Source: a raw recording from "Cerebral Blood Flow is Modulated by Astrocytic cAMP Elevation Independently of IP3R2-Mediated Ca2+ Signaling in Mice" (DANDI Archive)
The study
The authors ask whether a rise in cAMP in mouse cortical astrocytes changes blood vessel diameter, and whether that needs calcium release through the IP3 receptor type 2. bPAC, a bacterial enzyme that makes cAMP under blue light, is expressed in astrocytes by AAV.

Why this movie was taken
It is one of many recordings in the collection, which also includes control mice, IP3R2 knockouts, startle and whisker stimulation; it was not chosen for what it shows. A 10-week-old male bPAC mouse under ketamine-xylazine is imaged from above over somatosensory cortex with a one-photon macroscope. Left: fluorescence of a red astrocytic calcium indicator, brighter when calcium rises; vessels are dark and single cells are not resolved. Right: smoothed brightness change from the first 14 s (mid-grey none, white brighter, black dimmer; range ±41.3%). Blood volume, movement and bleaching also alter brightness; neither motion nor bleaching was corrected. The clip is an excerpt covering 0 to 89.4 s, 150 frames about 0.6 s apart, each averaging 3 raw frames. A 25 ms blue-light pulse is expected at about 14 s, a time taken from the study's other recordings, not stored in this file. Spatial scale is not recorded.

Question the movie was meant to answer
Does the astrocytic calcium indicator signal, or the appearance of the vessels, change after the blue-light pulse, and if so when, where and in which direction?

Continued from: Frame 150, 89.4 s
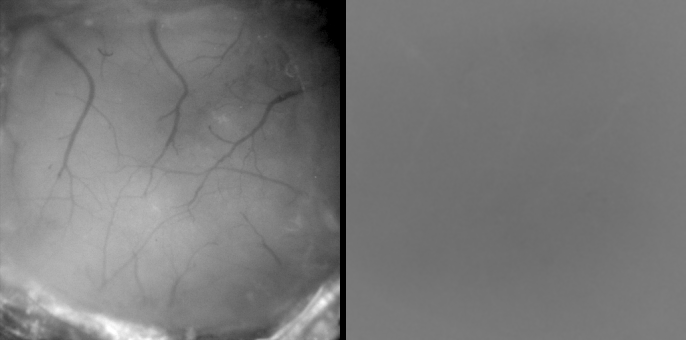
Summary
Astrocytes clear cytosolic calcium with pumps and release it from the endoplasmic reticulum, largely through IP3R2; here blue light should make bPAC raise their cAMP. They rested until 14.4 s. By 15.6 s, 1 to 2 s after the expected pulse, astrocytes in one broad cortical patch raised calcium together, with weaker rises around it and in a separate far band. The patch's centre gained about 10% by 16.2 s and nearly 40% by 18.0 s, then exceeded the map's ceiling from 18.6 s until about 22 s, peaking near 20 s; the rest peaked at 20.4 to 21 s. The rise strengthened in place without a travelling front, suggesting a shared trigger. Clearance then dominated: just under a quarter above baseline remained at 25.2 s, about 2% at 33.6 s and none from about 35 s. The signal sank to about 7% below baseline by 51 s, eased to about 6% by 62 s and stayed there to 89.4 s. Whether that undershoot is low calcium or added blood is unresolved; bleaching probably adds a minor part.

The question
Partly answered. The calcium indicator clearly changes: it brightens from about 15.6 s, most strongly in the patch around finer vessel branches, more weakly in surrounding cortex and the far band, then returns to baseline and goes below it (frames at 16.2, 18.0, 25.2, 39.6 and 89.4 s). A second recording of this mouse repeats this, other bPAC recordings rise too, and a control mouse given the pulse shows no rise, so the response probably needs bPAC. The large trunks do not dilate: their width stays within about 2% throughout the transient. Their dark lines in the change map at 18 to 25 s scale mostly with the astrocytes' glow, with at most a slight extra absorption near 24 s. Steady faint pale lines later mostly mirror the undershoot. Fine-vessel changes remain possible. Without a knockout here, the link to IP3R2 is not established, and cAMP itself is not measured.

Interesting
First, the patch and far band brighten almost simultaneously, with less responsive tissue around the trunks between them. A similar patch and band recur in other bPAC mice, which favours light delivery, window geometry or shared anatomy over chance expression in one animal. I am confident of the pattern but not the cause. Mapping the light and both proteins by histology, then moving the light spot, would test it.

Second, the undershoot first appears beside the patch, then is deepest over the patch, and its final map closely mirrors the earlier rise. It could reflect lowered resting calcium or more absorbing blood. A control mouse dims by only about 2% over the whole recording, so bleaching explains perhaps a third if it is similar here. I am sure of the dimming, unsure of its origin. A calcium-insensitive red reporter, haemoglobin imaging and no-pulse recordings would separate these.

Third, calcium clears within about 21 s and no second surge follows. In neurons, cAMP-gated currents driven by bPAC halve only about 10 s after their peak (PMC8522238), so cAMP may outlast part of the decay; release may then desensitise or stores may deplete. The single transient is clear; desensitisation is a guess. Simultaneous cAMP imaging, paired pulses at varied intervals and a store-calcium sensor could test it.

